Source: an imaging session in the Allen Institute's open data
# A motor cortex neuron that grew quieter when it was needed

In this session a mouse could earn water by activating one chosen neuron in its motor cortex. That neuron turned out to belong to a small minority that fire freely at rest and are held down during the task. While a third of the active cells around it at least doubled their activity, it dropped to a quarter of its resting level.

At first this cost the mouse little. It was rewarded on 93% of the first 40 trials, helped by flicker in the optical signal that moved the water spout even when the neuron was silent. Then the free rewards dried up and success fell to 54%. The experimenter noted that the threshold sat too close to the noise and that the mouse had a hard time learning.

The accident also had a use. The spout often crept into reach before it would give water, so the mouse licked both with and without reward. This exposed two sets of cells that trade places in the middle of a licking bout, within half a second of the water arriving.

## The circuit and the experiment

Layer 2/3 of motor cortex is a network of excitatory pyramidal cells and inhibitory interneurons. It combines input from sensory cortex, frontal cortex and thalamus, and drives the deeper cells that send commands out of the cortex. A brain-computer interface tests how finely an animal can steer this network, since the experimenter decides which cell counts. In other mice on this task, the chosen "conditioned neuron" roughly doubled its activity within 40 trials while most of its neighbours changed little (Daie and colleagues, 2026, bioRxiv preprint).

The mouse here was a head-fixed, 15-week-old female in her fifth session. Her excitatory neurons made the calcium indicator GCaMP6s, which brightens when a cell fires. A two-photon microscope followed 382 active cells in a patch of primary motor cortex about 0.8 mm wide and 150 µm deep. Brightness changes are given as ΔF/F, the change relative to baseline. "Activity" means firing estimated from the rises in brightness, and a "burst" is a distinct rise of at least 60%.

Each trial began with a tone and the spout out of reach. The conditioned neuron's brightness moved the spout closer in steps, and 13 steps within ten seconds made water available. The mouse completed 145 trials in 26 minutes and earned 94 rewards. A few minutes of rest came before and after. At each end of the session, a laser also stimulated 50 sites through the light-gated channel ChRmine, to show how cells influence their neighbours. All measurements below come from this one session in one mouse.

## 1. The task recruits a third of the cells and suppresses a few

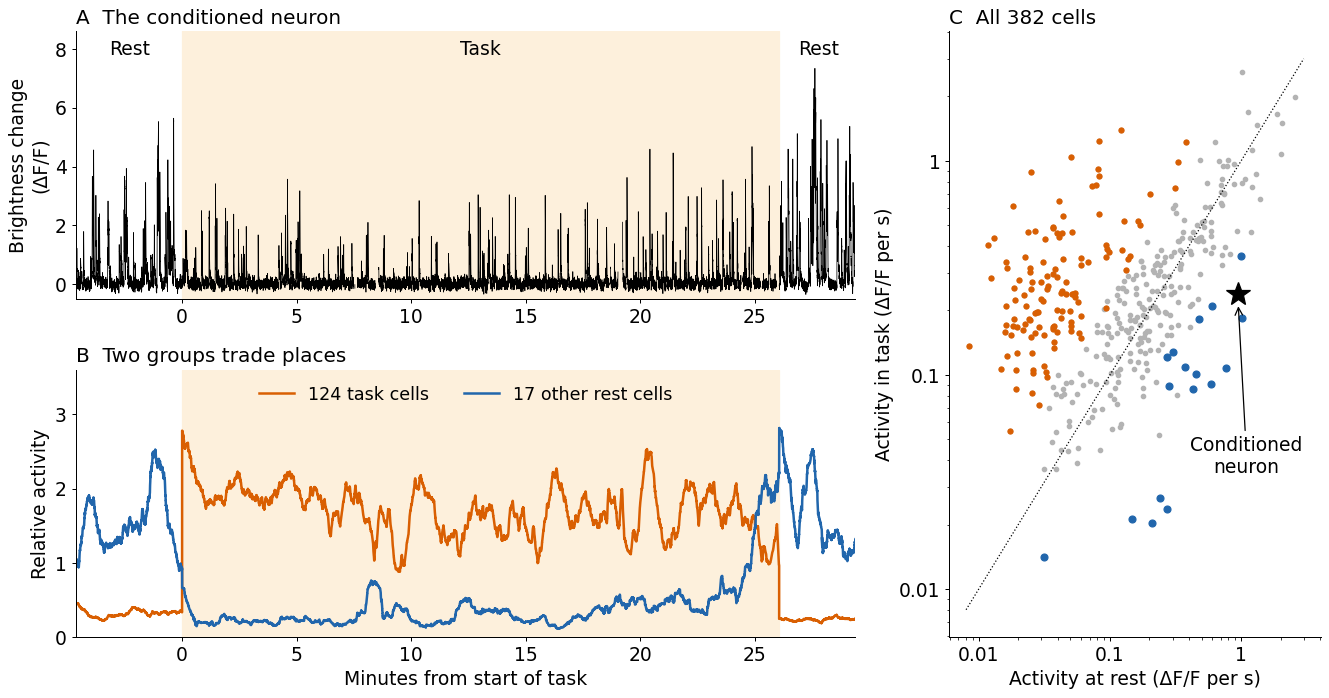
The conditioned neuron fired 12 bursts a minute before the task, 5.5 during it and 15 afterwards (panel A). Its average ΔF/F went from 0.47 to 0.17 and then to 0.97. It was so busy at rest that this fall still left it about as active as the typical cell in the task.

Few cells behaved this way. Only 18 of the 382, this one included, were less than half as active in the task as in both rest periods. These "rest cells" were outnumbered by 124 "task cells" that at least doubled their activity, many of them from near silence (panels B and C). The switch was fast: in the first minute of the task, the typical rest cell was already down to about a tenth of its resting level. It was also reversible. The ranking of cells from busiest to quietest was much the same in the two rests (correlation 0.85), but quite different between the first rest and the task (0.42).

The groups are not a fluke of two short rests. Compared with the separate laser periods, when the mouse also had no task, rest cells ran at 27% of their usual level and task cells at about four times theirs. A shift of focus is unlikely too, because the fine pattern of the tissue matched between task and rest as well as it did between the two rests.

The probable cause is a change of behavioural state. In deeper layers of mouse motor cortex, movement quiets some cells by steadying their membrane voltage and excites others through a drive that depends on noradrenaline (Schiemann and colleagues, 2015, Cell Reports). Something similar may operate here, although no record of body movement or arousal was available. Whatever the cause, a cell's liveliness at rest was a poor guide to how it would serve in the task.

## 2. Noise earned many of the early rewards

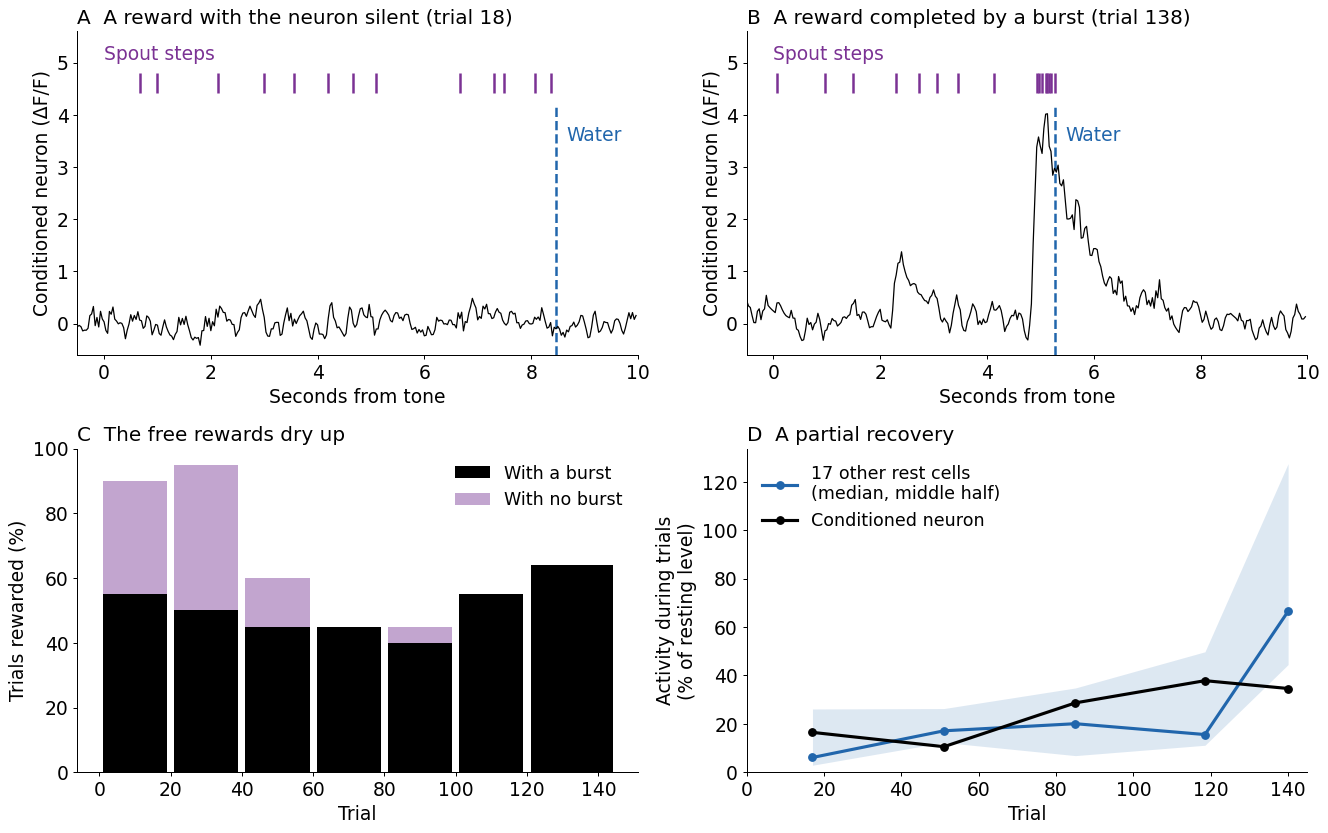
The neuron did control the spout, which took 6.9 steps a second while the cell was active. But the spout also took 1.0 step a second while the cell was silent, and those steps made up 53% of the total. On average they followed a flicker lasting a single image, about 33 ms. Real firing leaves a slow calcium tail, so these flickers were measurement noise. Twenty of the 94 rewards came with no burst at all (compare panels A and B).

To succeed, the spout had to average 1.3 steps a second. In the first 40 trials noise alone supplied 1.6, and 16 of 19 trials without a burst were rewarded. Later, noise supplied 0.9, and only 4 of 33 such trials were rewarded. The likely cause was a 7% dimming of the cell's baseline, matched by the tissue around it, though an unrecorded change of threshold cannot be excluded. From trial to trial, the rate of noise steps tracked that baseline closely (correlation 0.74).

The loss of free rewards accounts for nearly the whole fall in performance (panel C). Rewards that involved a burst came on 53% of the first 40 trials and 50% of the rest. For the circuit, the early trials were a poor lesson. Any mechanism that strengthens the activity preceding reward would, on 16 of the first 37 rewards, have strengthened a state in which this neuron was silent.

## 3. The neuron fired in the pause after licking

Within the task, the conditioned neuron kept to a rhythm set by drinking. It began only 6 bursts in five minutes of licking, where chance timing predicts 26. That is 1.2 bursts a minute, against 9.5 in the two seconds after a bout ended and 5.2 in the remaining trial time. Part of the silence could be an ordinary pause, since bursts brought the spout and licking therefore tended to follow them.

The next tone usually came about four seconds after a reward, close to the time when the cell resumed firing. This produced the best-looking trials of the session. Twelve rewards arrived within 1.2 seconds of the tone, and in 11 of them the burst was already under way when the tone sounded. These were not quick responses to the cue. A likely explanation is that the cell was released from suppression as drinking ended, although the mouse may also have anticipated the next trial.

## 4. The neuron recovered in part, and learning is only one explanation

Once the free rewards had stopped, the neuron became more useful (panel D above). Between the first and second halves of the task, its bursts during trials rose from 3.9 to 7.1 a minute, leaving aside time spent licking. Between trials they did not rise (10.3 and then 7.1 a minute, a difference within chance). Its activity during trials grew 2.2-fold, against 1.25-fold for the typical cell. More firing in the period when it pays is what learning should look like.

Other facts urge caution. Fifty-four cells that had no control over the spout grew more. The rise in bursts is borderline once slow fluctuations are allowed for (p = 0.06). Even late in the task, the cell reached only about 40% of its resting activity during trials.

The other rest cells also grew, which suggests a common drift back towards rest. Their rise, however, came mostly in the last ten trials. Without those trials the typical one grew only 1.1-fold, while the conditioned neuron still grew 2.2-fold. It therefore recovered earlier than most of its kind, although nearly a third of them outgrew it. Modest, late learning is plausible, but this session does not establish it.

## 5. Licking changes which cells are active far more than it changes the total

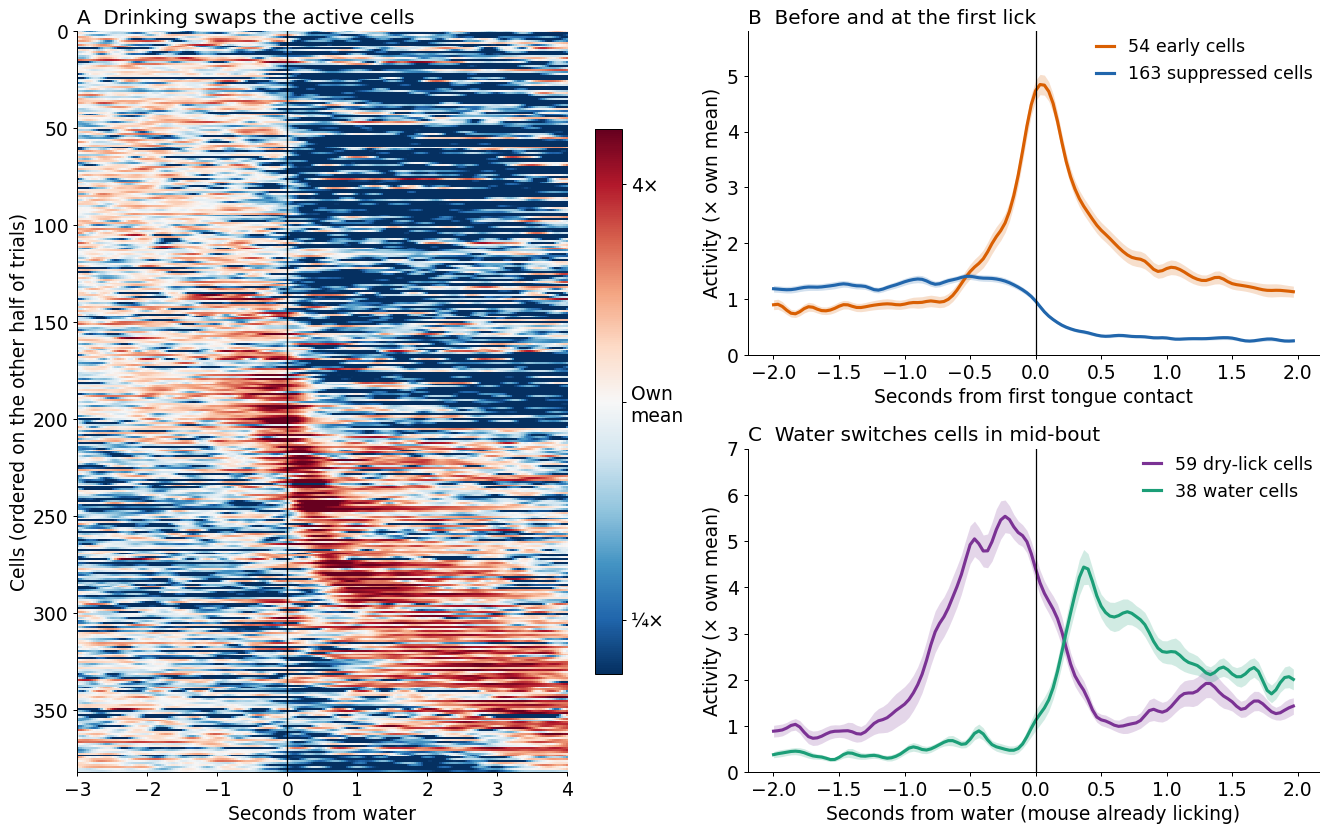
Drinking reorganised most of the network (panel A). In the two seconds after water, 113 cells (30%) were more active than while the mouse waited for the spout, typically sevenfold. A larger group of 163 cells (43%) was suppressed, typically to 15% of its waiting level. Summed activity surged by about 40% as the tongue first met the spout, but the two changes then nearly cancelled, leaving it only 7% above waiting over this period. The excited cells peaked at different delays, forming a sequence that lasted several seconds. Excited and suppressed cells were intermingled, with only a faint tendency for neighbours to agree.

The change began before the tongue reached the spout (panel B). A group of 54 early cells reached twice its waiting level about half a second before first contact. It peaked at contact at about five times its task average, over seven times its waiting level. It rose just as early when no burst had brought the spout in. Only contacts were recorded, so this lead may include licks that fell short as well as preparation.

The suppressed cells gave way later, completing half of their fall within about a tenth of a second of contact. They did not need water for this: 155 cells were suppressed during licks at a dry spout. Stray light from surrounding tissue does not explain the suppression, since 96% of the suppressed cells still dimmed with no correction for it.

This fast suppression is distinct from the slow suppression of the rest cells. The cells silenced by drinking were typically 1.7 times more active during waiting than at rest, so the task engaged them and licking interrupted them. The order of events, a brief surge followed by a return towards the earlier total, suggests that lick-related cells recruit interneurons, which then silence the waiting cells. Interneurons were not imaged, and a withdrawal of outside drive could look the same.

## 6. Water switches the active cells in the middle of a bout

The mouse often began licking one or two steps before the spout would deliver. She licked at a similar pace either way, 6.8 times a second when dry and 7.4 with water. Yet the cortex treated the two very differently. Fifty-nine cells clearly preferred dry licking and 38 clearly preferred licking with water.

The clearest evidence comes from 21 trials, not used to pick these cells, in which water arrived after the mouse had already licked for 0.3 to 1.1 seconds (panel C). The dry-lick cells fell from 5.2 to 1.3 times their task average, and the water cells rose from 0.6 to 3.5. The groups crossed about 0.2 seconds after the water, within two licks. Both changed in the expected direction on all 21 trials. In bouts that stayed dry, no such switch came at the same point in the bout.

These cells thus distinguish trying to get water from consuming it. Monkey motor cortex contains neurons that fire more when a reward fails to come (Ramkumar and colleagues, 2016, PLoS One), but two results argue against a simple "no water" signal here. The dry-lick cells stayed quiet during the last licks of rewarded bouts, 2.5 to 4 seconds after delivery, when the drop had presumably gone. And just before the first contact, they were already more than twice as active in bouts that began dry as in bouts rewarded at once. Dry licks were aimed at a slightly more distant spout, which could explain this. The best guess is that one group accompanies long or effortful reaches of the tongue, and the other accompanies taste and swallowing.

## 7. Most cells keep their role, and those that change mostly go one way

A cell's preference for drinking or waiting was largely stable. Between the first and last thirds of the rewards, about 18 minutes apart, preferences correlated at 0.74. Of 296 cells with at least a twofold preference early on, 82% leaned the same way at the end.

Part of the remaining change was real, because equally large sets of interleaved trials agreed at 0.93. Twenty-six cells reversed to a twofold preference in the opposite direction, compared with three at most between interleaved sets. Of the 26, 22 moved from drinking to waiting, although fewer than half had a dependable preference at both ends. Their baseline brightness was no less stable than that of other cells, which argues against their drifting out of focus.

With every cell counted equally, activity during waiting grew by about 36% while activity during drinking grew by 16%. Summed activity, which the busiest cells dominate, showed no such tilt. As waiting stopped paying by itself, the mouse may have tried more movements or strategies in that period. Declining thirst is another possible cause.

## 8. A few driven cells suppress a wide surround

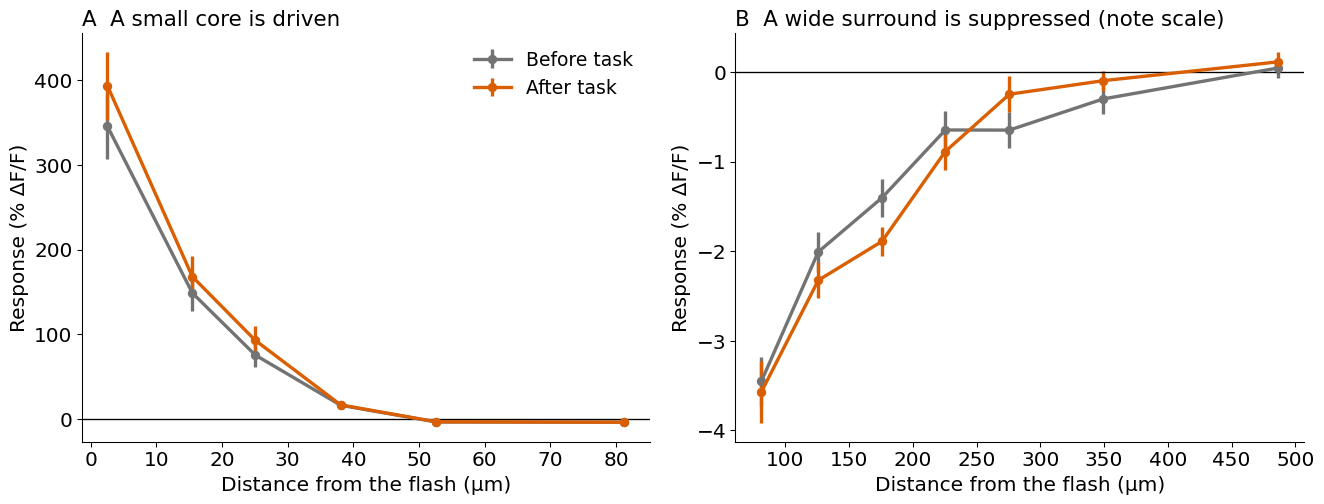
Each laser flash lasted about 60 ms and was aimed at one cell, but it drove a small cluster (panel A). Three quarters of the tracked cells within 30 µm responded. In all, about three tracked cells responded per site, and others were probably driven unseen.

Farther out, the effect reversed (panel B). Cells 100 to 200 µm away dimmed by 1.9% of baseline, relative to their response to distant flashes. This happened at 49 of the 50 sites, and it was slightly larger (2.4%) without any correction for stray light. Suppression was deepest 0.2 to 0.3 seconds after the flash and had largely faded by 300 µm. The busiest third of the cells dimmed by 3.4% and the quietest third by 0.7%, as expected if ongoing firing was being interrupted.

Daie and colleagues found a similar surround when stimulating ten sites at once. Here a single site was enough. The probable route runs from the driven pyramidal cells through local interneurons to their neighbours. This shows that the patch has the kind of competition that could rein in total activity during licking, though it does not show that licking uses it.

The task left no clear mark on these interactions. The surround measured 1.6% before and 2.1% after, a difference within chance. Direct responses kept almost exactly the same pattern (correlation 0.97). They looked slightly larger afterwards, but the imaging laser was also stronger then. Effects on individual distant cells repeated too poorly (about 0.1) to reveal changes in single connections.

The conditioned neuron lay 12 µm from one site and was driven by it. Relative to its baseline brightness in each period, its response grew by about 15% after the task. The typical direct response grew by about 5%, and a third grew more than this cell's. Its spontaneous signal, doubled just after the task, was only 20% higher in the second laser period than in the first. There is little sign that the cell had become lastingly or uniquely more excitable.

## What the session suggests

Cells in this patch of motor cortex were sorted on at least three timescales. Entering the task changed the active population for many minutes, licking changed it for seconds, and water changed it again within two licks. The conditioned neuron was held down during the task and seldom began a burst during licking. One guess follows, which other sessions could test: a neuron is hard to condition when the state of working for reward suppresses it, and harder still when its silence is sometimes rewarded.

